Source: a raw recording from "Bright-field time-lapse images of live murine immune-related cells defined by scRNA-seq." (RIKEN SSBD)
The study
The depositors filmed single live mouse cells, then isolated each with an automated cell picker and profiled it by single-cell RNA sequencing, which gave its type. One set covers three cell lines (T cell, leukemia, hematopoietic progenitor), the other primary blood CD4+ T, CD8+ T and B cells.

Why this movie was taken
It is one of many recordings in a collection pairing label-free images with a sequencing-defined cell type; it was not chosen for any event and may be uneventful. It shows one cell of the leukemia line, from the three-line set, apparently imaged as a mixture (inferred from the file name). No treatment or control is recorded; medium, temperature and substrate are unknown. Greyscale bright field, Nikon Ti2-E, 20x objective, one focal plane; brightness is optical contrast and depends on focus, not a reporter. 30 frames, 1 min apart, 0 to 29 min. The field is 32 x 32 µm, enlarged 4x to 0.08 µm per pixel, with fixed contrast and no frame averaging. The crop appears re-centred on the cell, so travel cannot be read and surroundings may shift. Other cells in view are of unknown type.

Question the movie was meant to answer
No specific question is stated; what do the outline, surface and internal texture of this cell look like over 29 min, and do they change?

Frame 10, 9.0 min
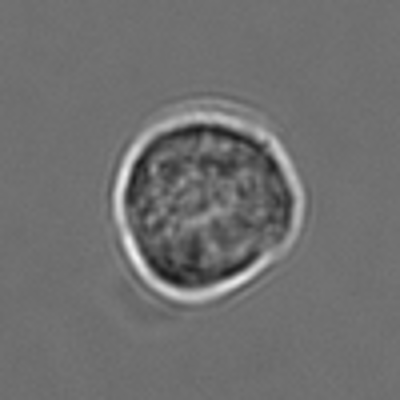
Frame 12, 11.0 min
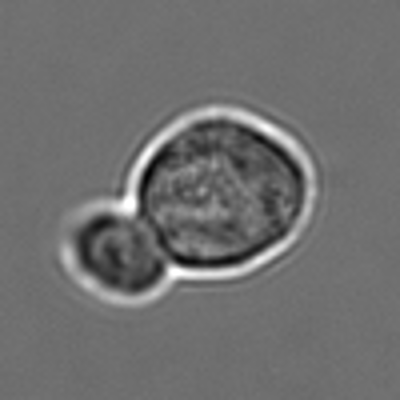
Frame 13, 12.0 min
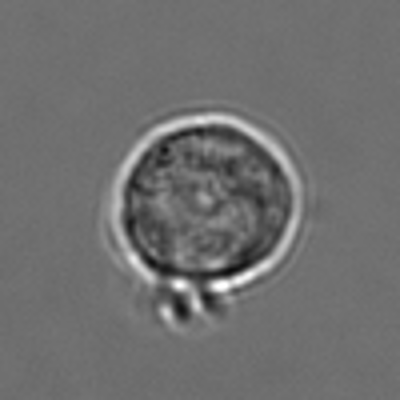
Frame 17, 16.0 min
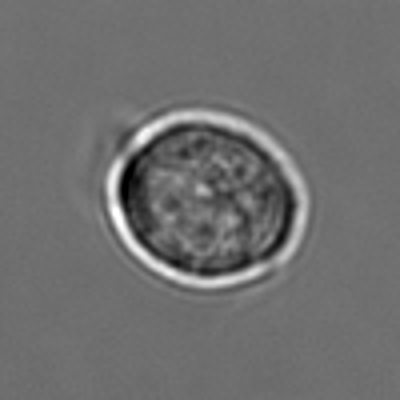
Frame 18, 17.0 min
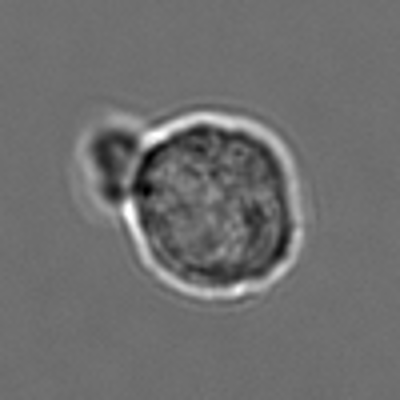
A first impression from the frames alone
Dense, rounded lobes repeatedly follow a pale veil or sheet, so they may be collapsed lamellae rather than fresh blebs. Seen: a faint shadow then an irregular pale outgrowth (9-10 min) comes before the dark lobe at 11 min. A thin veil (16) comes before the dark lobe at 17. A broad low-contrast veil beside a knob (18) comes before the dense stalked lobe at 19. A clear forked sheet (25) is followed by a crumpled stub (26), a knobbly lobe (27), a compact dark head (28) and a thin stalk (29). The notes treat most of these as separate bleb or pseudopod events. Inference: one cycle could link them, in which a thin actin-rich sheet spreads, loses adhesion, crumples, and is compacted by contraction into a uropod-like knob before resorption. Established: thin ruffles and lamellae have little organelle content, while folded membrane or crowded organelles give strong contrast. Counter-evidence: the 26 min stub is smaller than the 27 min lobe, the fork at 7 min is followed by no dense lobe at 8, and a veil could be the same lobe out of focus.

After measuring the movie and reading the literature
Pale veils before dense lobes in one cell
In one mouse leukemia cell, three of four named dense lobes appeared one to two minutes after a faint outgrowth on the same side, but whether the faint sheet crumples into the lobe could not be tested and the pattern did not clearly repeat in five other movies.

No test of mechanism could be run: following sheet membrane into a lobe needs fast 3D imaging with labels. What follows concerns order in one cell.

This round leukemia cell is quiet for about six minutes, then repeatedly pushes out material from one flank at a time. In three of four named episodes a faint outgrowth precedes a dense lobe by one to two minutes at nearly the same angle: 238 to 209 degrees, 157 to 154, and 310 to 326-337. In the fourth, at 18-19 min, veil and knob are already together. Veil-then-lobe matching exceeds shuffled or rotated controls (p=0.002, 0.0003) and lobe-then-veil does not (p=0.29, 0.25); the asymmetry survives threshold changes and removal of the last burst (33). The test was chosen after the pattern was noticed, and frames are not independent.

Much speaks against a strict cycle. Same-frame overlap of veil and lobe is just as strong (25). Veils at 7, 12, 15 and 21 min, and the strand at 26-29 min, are not followed by a lobe on their flank, and a veil follows the 11 min lobe. Interior texture is too weak to exclude rolling (26).

Collapse of the sheet is not supported, though not refuted. Between 25 and 28 min the sheet falls to a stub before a larger lobe appears (21.7, 2.3, 16.4, 20.2 um2; 25), which reads as regrowth. Lobes hold tens of cubic microns or more (37, approximate), whereas a veil of 9-28 um2 holds 2-11 if a few tenths of a micron thick, a thickness I assumed. Inflow of cytoplasm, as in a bleb or knob, is my inference.

The cycle clearly repeats in 0 of 5 other movies. Two of three other leukemia cells carry a long-lived knob with veils mostly at the opposite pole (10, 11, 17, 19); the third has only small veils (12, 18); a progenitor has neither (13). A T cell gives a weak hint (veil-to-lobe p=0.024; 25). Four of these were judged by eye.

Could the recording make it? There is no averaging or projection, frames are not repeated (13), and fourfold enlargement cannot create micron-sized objects. Re-centring removes travel but not angle about the body. A single focal plane could: the smooth shadows at 9 and 16 min may be off-plane starts of the same bulges. Simulated defocus fits their faintness poorly (32, 37), but a weak phase object is also faint exactly in focus and my detail index did not discriminate (31). One-minute gaps hide whether lobes inflate directly.

The record is silent (8) and no source paper was found (9, 24). The nearest paper opened, on sheets, uropods and blebs in T cells (34), lacks this order in the passages read; two closer-sounding papers were not opened. What remains is a suggestive order in one cell, most likely an ordinary protrusion cycle.

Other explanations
(a) Collapsed, compacted lamella (first reader): about 12%. For: order, crumpled look at 10 and 26-27 min. Against: assumed-thickness volume shortfall, regrowth after the stub, veils in two sister leukemia cells come and go without making the knob. Not refuted.
(b) Uropod-like knob with a neighbouring ruffle and no lineage: about 18%. For: 2 of 3 other leukemia cells carry a dense knob; strong same-frame overlap (25). Against: there veils lie mostly opposite; here they share the flank and the knob is transient.
(c) Veil is an off-plane or just-starting lobe: about 10% as sole cause. Simulated defocus of a 5 um sphere at condenser NA 0.3-0.5 kept rms 0.03-0.14 over +-10 um apart from focus (32), while veil boxes are near a tenth of lobe rms (37, diluted by margin), so simple defocus fits poorly. The near-zero contrast exactly in focus goes against that reading, since a weak phase object can look faint there. The detail index (8 min disc 0.27; veils 0.66, 0.52, 0.32; in-focus lobe 0.30) is not discriminating (31).
(d) Chance order or cell rolling: about 10% (25, 26, 33).

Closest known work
Nearest opened: PMC2808253: T cells, including the CCRF-CEM line, have a lamellipodium and uropod, and blebbing with an unstable uropod after nocodazole. Same: sheets, knobs and blebs in one leukemic cell type. Differs: drug-induced; no sheet-to-lobe order in the passages read. Left as new: only the same-flank veil-before-lobe order, three of four episodes in one untreated cell.
PMC3914813 (opened, 36): lamellipodia form and collapse over about 10 min in epithelial cells; collapse gives actin arcs, not lobes.
PMC4807848 (opened, 35): surplus membrane stored as bleb-like protrusions after rounding; whole-cell, many small protrusions.
PMC7028084 (opened, 28): lowering Arp3 replaces lamellipodia by balloon-like blebs in T cells; a genetic shift, not a sequence at one site.
PMC4749172 (opened, 27): Walker cells as separate blebbing and lamellipodial sublines.
PMC9337749 (opened, 39): bleb review; its references list PMC5010735 'Steering Cell Migration by Alternating Blebs and Actin-Rich Protrusions' and PMC3437886 'Cell Mechanics Control Rapid Transitions between Blebs and Lamellipodia'. Neither was opened; by title they are closer and may remove the remaining novelty.

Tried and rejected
First two segmentations lost lobes into the body (11, 17, 19 min) and failed at 27 min, or stopped before printing (20); replaced by a larger opening (25). Gain-4 views saturated (15, 16). Texture rotation to follow a flank: too weak (26). Detail index as a defocus test: not discriminating (31). Lobe outlines ran into box edges, so volumes are order-of-magnitude (37). Circular-shift p values rest on few shifts and are not relied on (33). Not run: numerical order test in the other three leukemia movies and the progenitor, and opening PMC5010735 and PMC3437886, because the calls were used up.

